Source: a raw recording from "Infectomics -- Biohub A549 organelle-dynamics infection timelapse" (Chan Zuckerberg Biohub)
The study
Live A549 human lung adenocarcinoma cells carrying fluorescent reporters are imaged in 3D over time on Mantis, a combined label-free and light-sheet microscope. With this marker, 45 fields were filmed with dengue virus (MOI 5) and 9 as uninfected controls. The collection follows organelles during infection; nobody chose this field for what it shows, so it may be uneventful.

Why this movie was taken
It is one dengue field (MOI 5). Left, fluorescence: green is SEC61B (endoplasmic reticulum), magenta is pAL40, a viral infection reporter. The record does not explain how pAL40 works; in general, flavivirus sensors of this kind are anchored in the endoplasmic reticulum and move into the nucleus once the viral protease cuts them. Right: label-free phase of the same field, one plane. 67 frames, 30 min apart, from 3 h to 36 h after infection (taking the archive's 'hours post perturbation' as the first frame); 0.227 µm per pixel. Fluorescence is a projection that may not span the cells' whole depth, shown at gamma 0.7 with fixed contrast; the brightest parts can saturate. Bleaching, drift and focus are uncorrected. Fields of one well can overlap.

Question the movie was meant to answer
How do the endoplasmic reticulum marker, the infection reporter and cell shape behave over time in cells given dengue virus?

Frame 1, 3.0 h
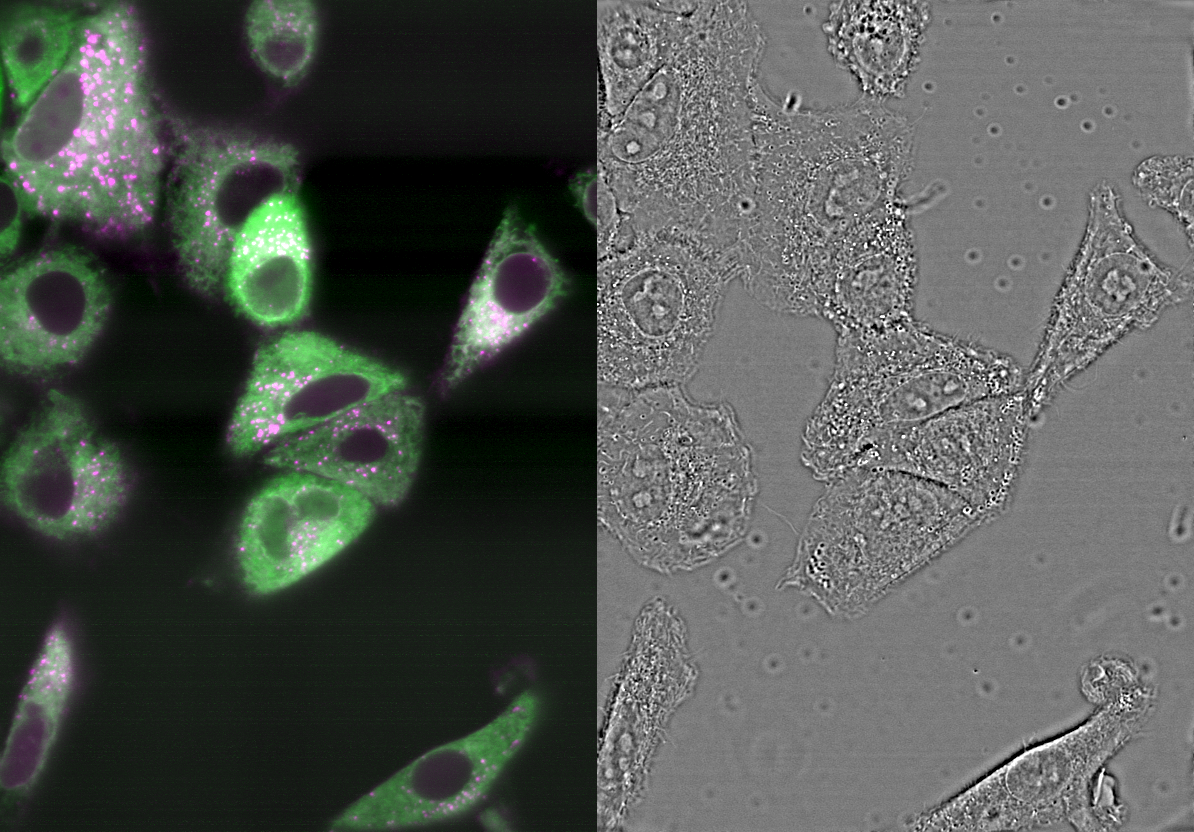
These A549 lung epithelial cells carry a marker on the membrane dengue virus will need. SEC61B is a subunit of the translocon, the channel that threads new proteins into the endoplasmic reticulum (ER). In other work, dengue's RNA genome is translated at this membrane into one polyprotein, cut by host enzymes and the viral NS2B-NS3 protease, and replication then folds the ER into vesicle packets. The experiment asks whether the ER reorganises, whether pAL40 shifts into nuclei as protease accumulates, and whether the cells stay healthy.

At 3 h the cells look uninfected or very early in infection, when virus would be entering and beginning translation. SEC61B forms a fine network that reaches toward the cell edges and outlines several nuclei, without obvious large clumps. Its level varies severalfold between neighbours, probably from uneven reporter expression. pAL40 lies in the cytoplasm, partly diffuse and partly in bright puncta, and most nuclei are dark, so there is no clear sign of protease cleavage. The faint haze over a few nuclei of bright cells could be out-of-focus ER. Because the puncta are present this early, they probably reflect reporter aggregates or lysosomal turnover rather than viral replication sites. Phase shows spread, attached cells with intact nuclei and distinct nucleoli.

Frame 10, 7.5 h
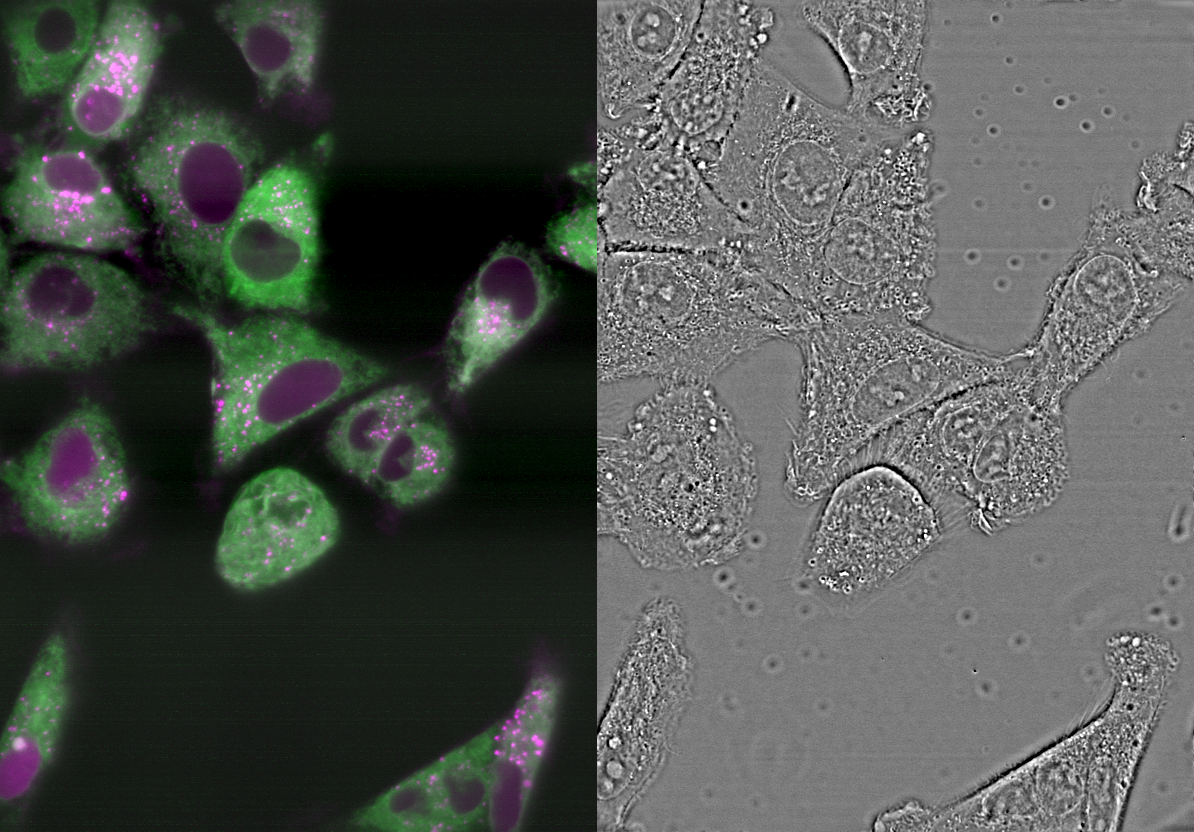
PAL40 is beginning to build up in nuclei, the direction expected if viral protease were releasing the reporter from the ER. The rise is gradual, from about 5 h in the cell at the left edge, whose nuclear signal roughly doubles by 7.5 h, and later in the large triangular cell and the cell above it. None of these divided, so mixing at mitosis cannot explain it. The strongly SEC61B-positive cell changes little, so timing varies between cells. Uninfected fields filmed alongside show no such rise by this time, so slow leakage of uncleaved reporter is unlikely. It is early all the same: a dengue reporter of the kind described entered nuclei from about 8 h in other cells [PMC9640912].

The cells are also still cycling. One central cell has divided by 3.5 h; the lower-right cell shows a metaphase-like ER-free band at 4 h, is two daughters by 4.5 h and respreads by 7 h; and the large punctate cell divides between 6 and 7 h. A lower cell has rounded by 7.5 h and lost its clear nuclear outline, probably entering mitosis. SEC61B otherwise shows no lasting clumping, and puncta pass to daughters.

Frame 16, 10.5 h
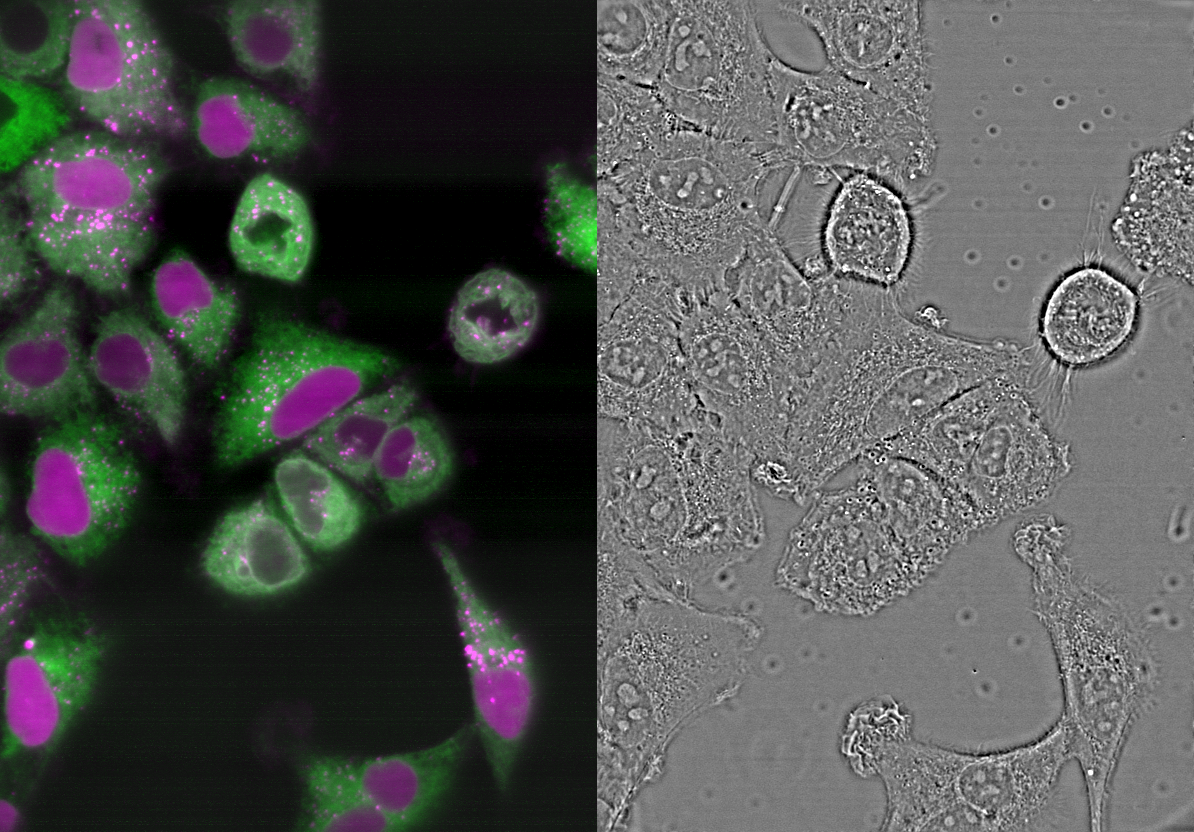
PAL40 is shifting more strongly into nuclei. In the triangular cell and the cells at the left and lower-left edges, none of which divides here, nuclei brighten steadily. In the triangular cell nuclear pAL40 about doubles between 7.5 and 10.5 h while cytoplasmic pAL40 falls relative to SEC61B. This pattern favours relocation of existing reporter, as protease release would produce, over a rise in total reporter alone.

Division helps separate the explanations. The large cell above the triangular one, already nuclear-positive, rounds at 9 h and disperses its pAL40. By 9.5 h its two daughters have refilled their nuclei, so the mobile pool is probably actively imported or retained. The lower rounded cell divides at 8–8.5 h, yet its daughters' nuclei stay dim through 10.5 h, so mitotic mixing is not sufficient. Uninfected cells likewise divide without loading their nuclei. From 10 h the left daughter carries a small ER-rimmed compartment beside its nucleus, perhaps a micronucleus left by that division.

The cells still enter mitosis: a left cell divides by 9.5 h, and the SEC61B-rich cell and right-hand cell have rounded by 10.5 h, their ER excluded from the chromosome region. Interphase ER shows no lasting collapse.

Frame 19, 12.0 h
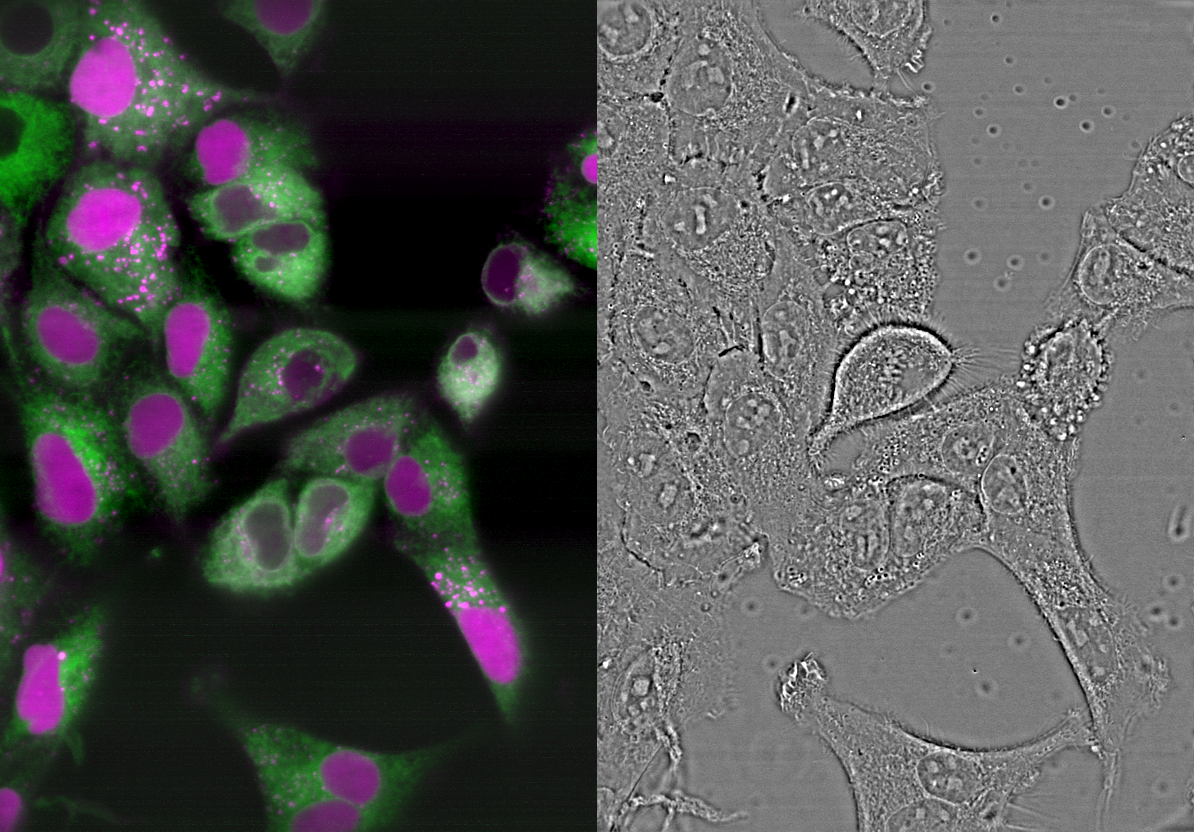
Nuclear pAL40 is still rising in most interphase cells, most clearly in the two large punctate cells at upper left and in the small pair beside the triangular cell. The reporter keeps relocating without any visible ER collapse.

The triangular cell gives a natural test of how the nuclear pool is held. At 11.5 h its nucleus is full of pAL40; by 12 h the cell has drawn in, with retraction fibres, and the signal has spread through the cytoplasm around a dim central region. Nuclear envelope breakdown on entering mitosis probably let it out, which fits soluble, released reporter. Leakage in a dying cell is possible, so the next frames matter.

The SEC61B-rich and right-hand cells have both divided by 11 h. The former's daughters re-form ER-bounded nuclei that stay dim; one has a small extra ER-free compartment, perhaps a micronucleus or nuclear lobe. The right-hand daughters' nuclei regain modest pAL40. The earlier lower pair remains dim over three hours after division, again showing that mitosis alone does not load nuclei.

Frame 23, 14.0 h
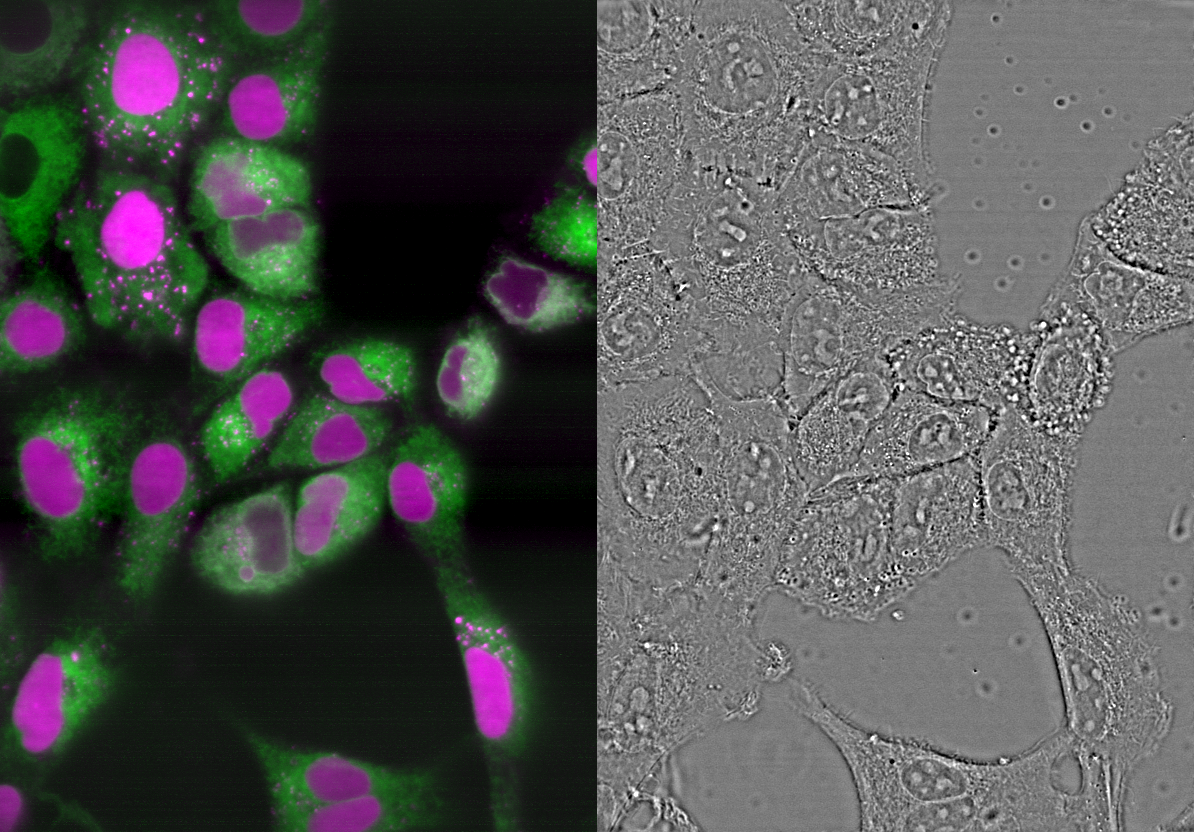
The triangular cell was dividing, not dying. By 12.5 h it is two daughters with pAL40 already collecting in their re-forming nuclei, and by 13 h those nuclei are well filled. Nuclear import is therefore fast, so the hours-long rise in undivided cells is probably limited by how quickly reporter is released from the ER, as expected if protease builds up gradually.

The long-dim lower pair now diverges: the right daughter's nucleus gains pAL40 while its sister's stays dim. Because they came from one mother, unequal inheritance or later differences in viral replication could explain this. The SEC61B-rich daughters also gain a little nuclear signal, mainly in the upper one. Their nuclei look lobed, and the lower one's extra compartment now appears joined to the main nucleus, favouring a lobe over a micronucleus.

A strongly SEC61B-positive cell at the left edge has a dark nucleus but also little pAL40 anywhere, so it cannot report infection. ER still shows no general collapse.

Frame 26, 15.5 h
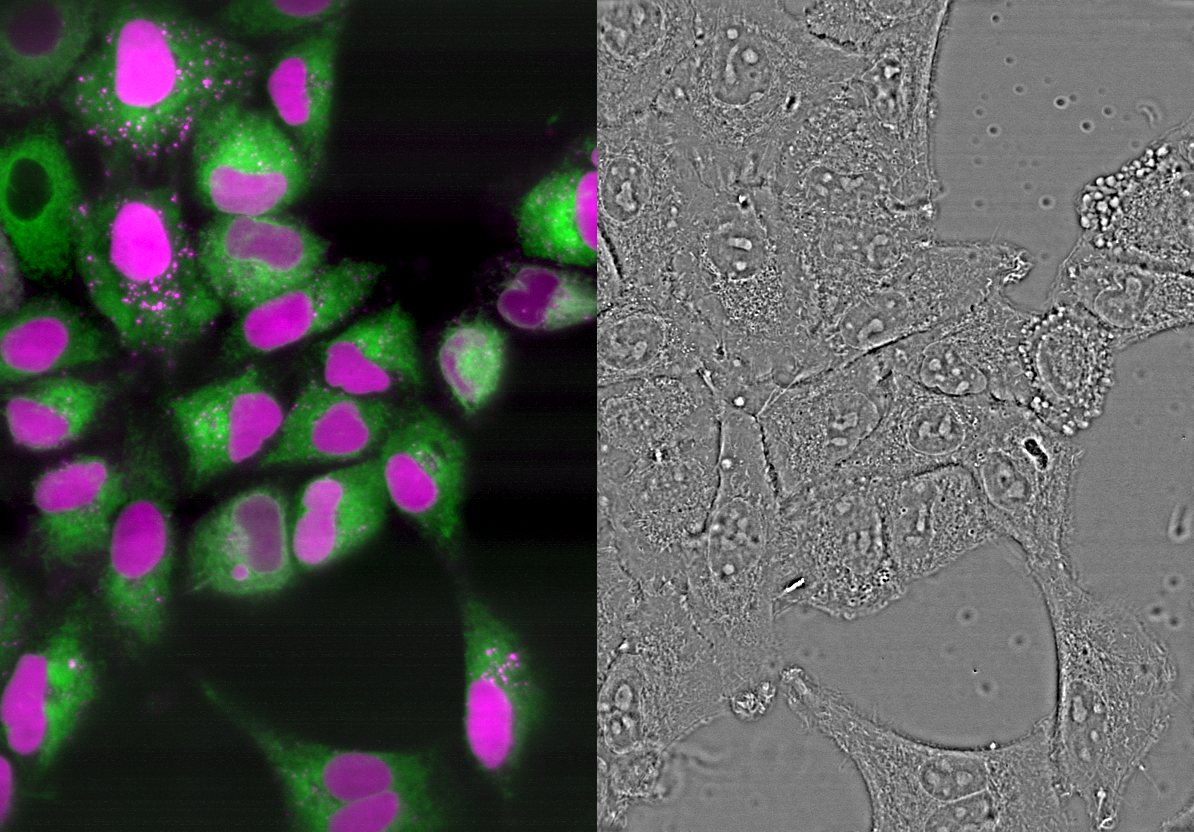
Another infected-looking cell has completed mitosis, repeating the release and recapture of nuclear pAL40. The large left cell still holds a full nucleus at 14.5 h. At 15 h it has contracted, its pAL40 has spread through the cytoplasm, and SEC61B surrounds an ER-free central region, consistent with an open nuclear envelope and chromosomes excluding the ER. By 15.5 h two daughters have re-formed, well-filled nuclei. This again suggests that import takes less than about 30 minutes and that the mobile reporter survives division.

The SEC61B-rich daughters, undivided since about 11 h, show the slower process: nuclear pAL40 climbs clearly in the upper one and less in the lower, probably as cleavage continues. In the lower pair, the left sister still lags the right.

The right-hand compact cell keeps a rim of bleb-like beads in phase, and the cell above it now shows a similar edge. A neighbour that was beaded at 14 h, soon after it was born by division, is smooth again. Uninfected cells show such beaded edges too, so this is probably reversible cortical blebbing, partly post-mitotic, rather than death or a viral effect. The ER remains spread without general collapse.

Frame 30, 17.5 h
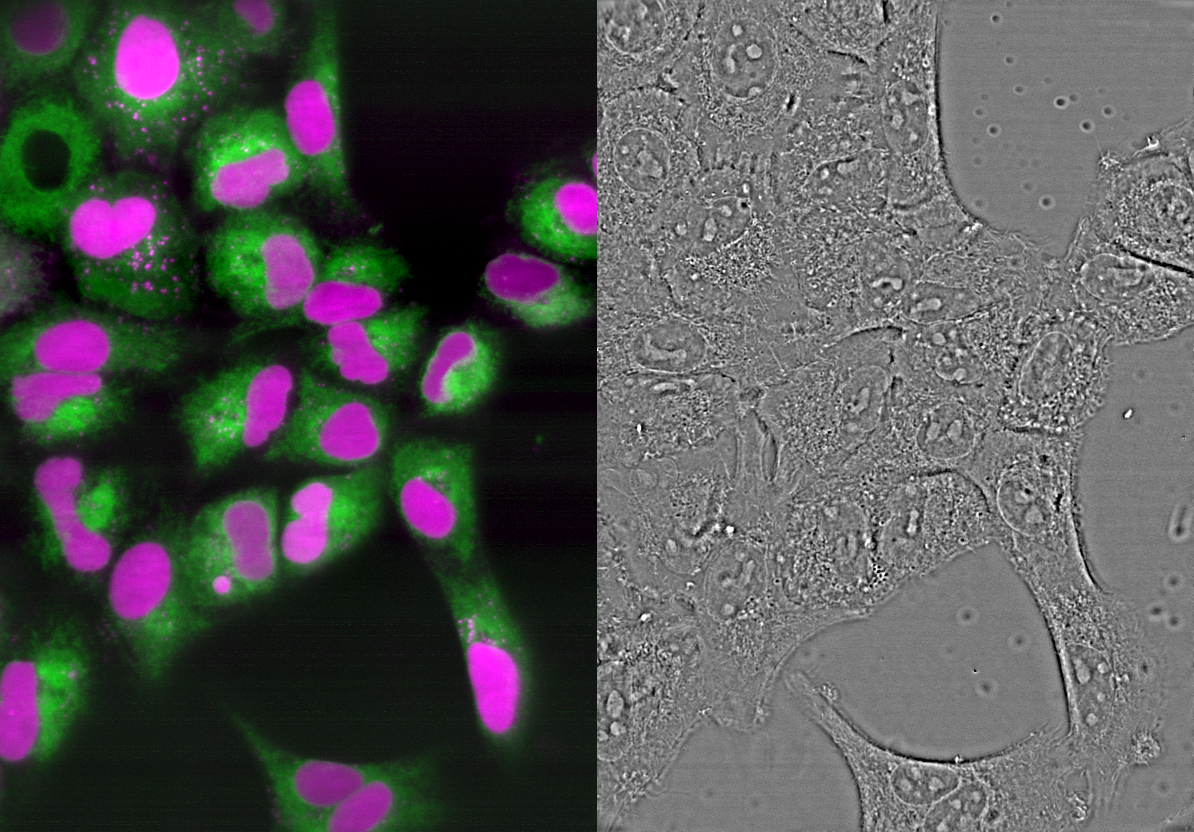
The infected-looking cells are now reshaping their ER and nuclei together. In several cells, SEC61B gathers into a dense patch on one side of the nucleus, and the nucleus dents or bends around it. The two daughters of the 15 h division show this best. The lower one's oval nucleus notches by 16–16.5 h and is a bent dumbbell by 17.5 h, with ER packed in the hollow; its sister at the left edge has a squared-off, then flattened nucleus pressed against similar ER. Both began deforming within about an hour of re-forming their nuclei, so imperfect nuclear rebuilding after mitosis may contribute. The compact right-hand cell, undivided since about 11 h, changes similarly. Between 14.5 and 16.5 h, 44% of the nuclear outlines measured were ringed by markedly lopsided ER, against 19% in uninfected fields, where kidney-shaped nuclei beside dense ER do occur. Flaviviruses are known to concentrate ER beside the nucleus [PMC10754076], and Zika makes kidney-shaped nuclei with NS3 in the hollow [PMC7354628], so this is a plausible cause. The large punctate cell's nucleus also becomes heart-shaped, but without a comparable ER patch.

pAL40 rises further in the lower SEC61B-rich daughter, the compact cell and its neighbour, consistent with continuing cleavage. The satellite body beside the lower pair's left nucleus is now nearly twice as bright as that nucleus, as a sealed, importing micronucleus could be. The compact cell loses most of its beads and the cell above it loses, regains and loses them, supporting reversible blebbing.

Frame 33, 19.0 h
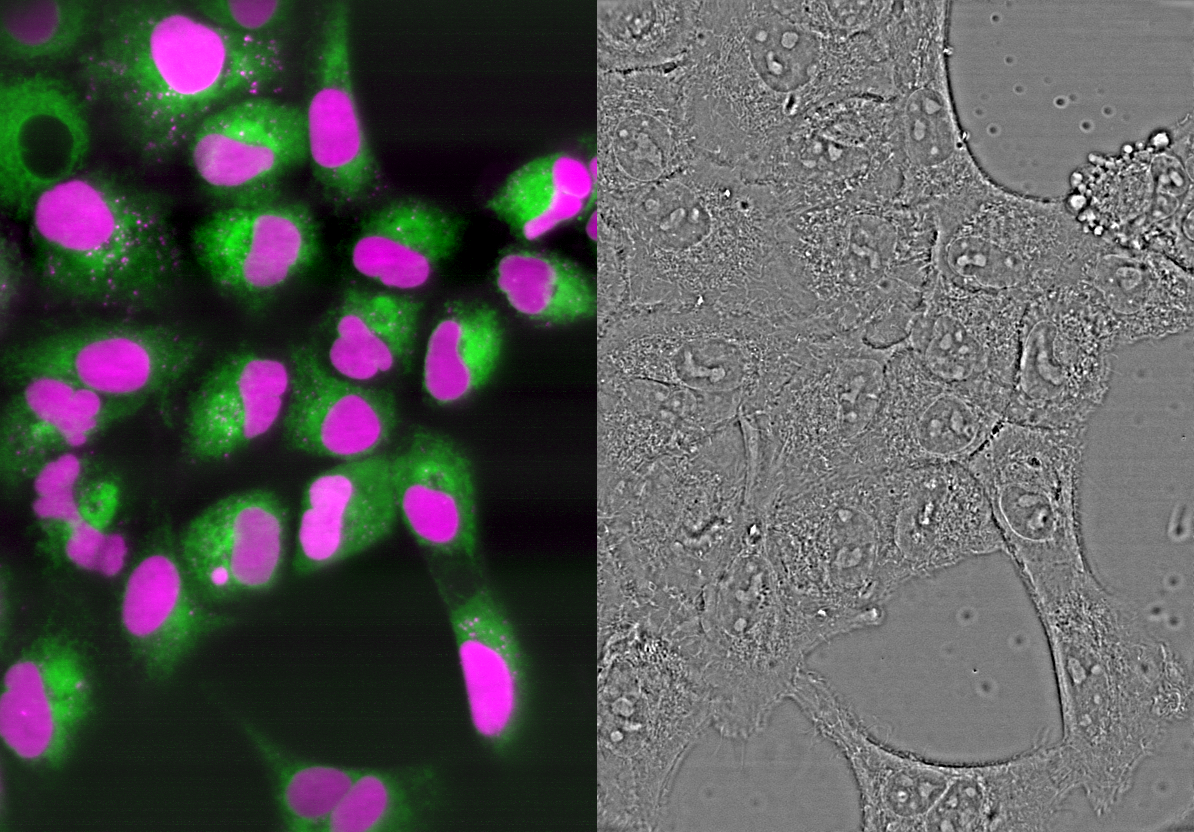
The infected-looking cells keep remodelling their ER beside the nucleus, and the nuclei are deforming further without an obvious general loss of their pAL40. In the lower-left cell the bent dumbbell becomes several lobes around a compact SEC61B ring with a dim centre; thin bridges may still join them. The central cell below the small pair gains a similar small ER-dense body in its nuclear notch, and the left-edge neighbour's nucleus turns lobed. This fits a growing juxtanuclear membrane compartment pressing on the nucleus, perhaps around the centrosome, though SEC61B alone cannot identify replication sites. The large punctate cell's heart-shaped nucleus rounds up again, so some indentation is reversible.

At the right edge, a cell rounds at 18 h and its pAL40 disperses; by 18.5 h a compact cell there has an intensely filled nucleus. Mitosis is likely, with a daughter re-importing reporter. However, its blebbing persists at 19 h and its nucleus looks bent, so early death or faulty division remains possible.

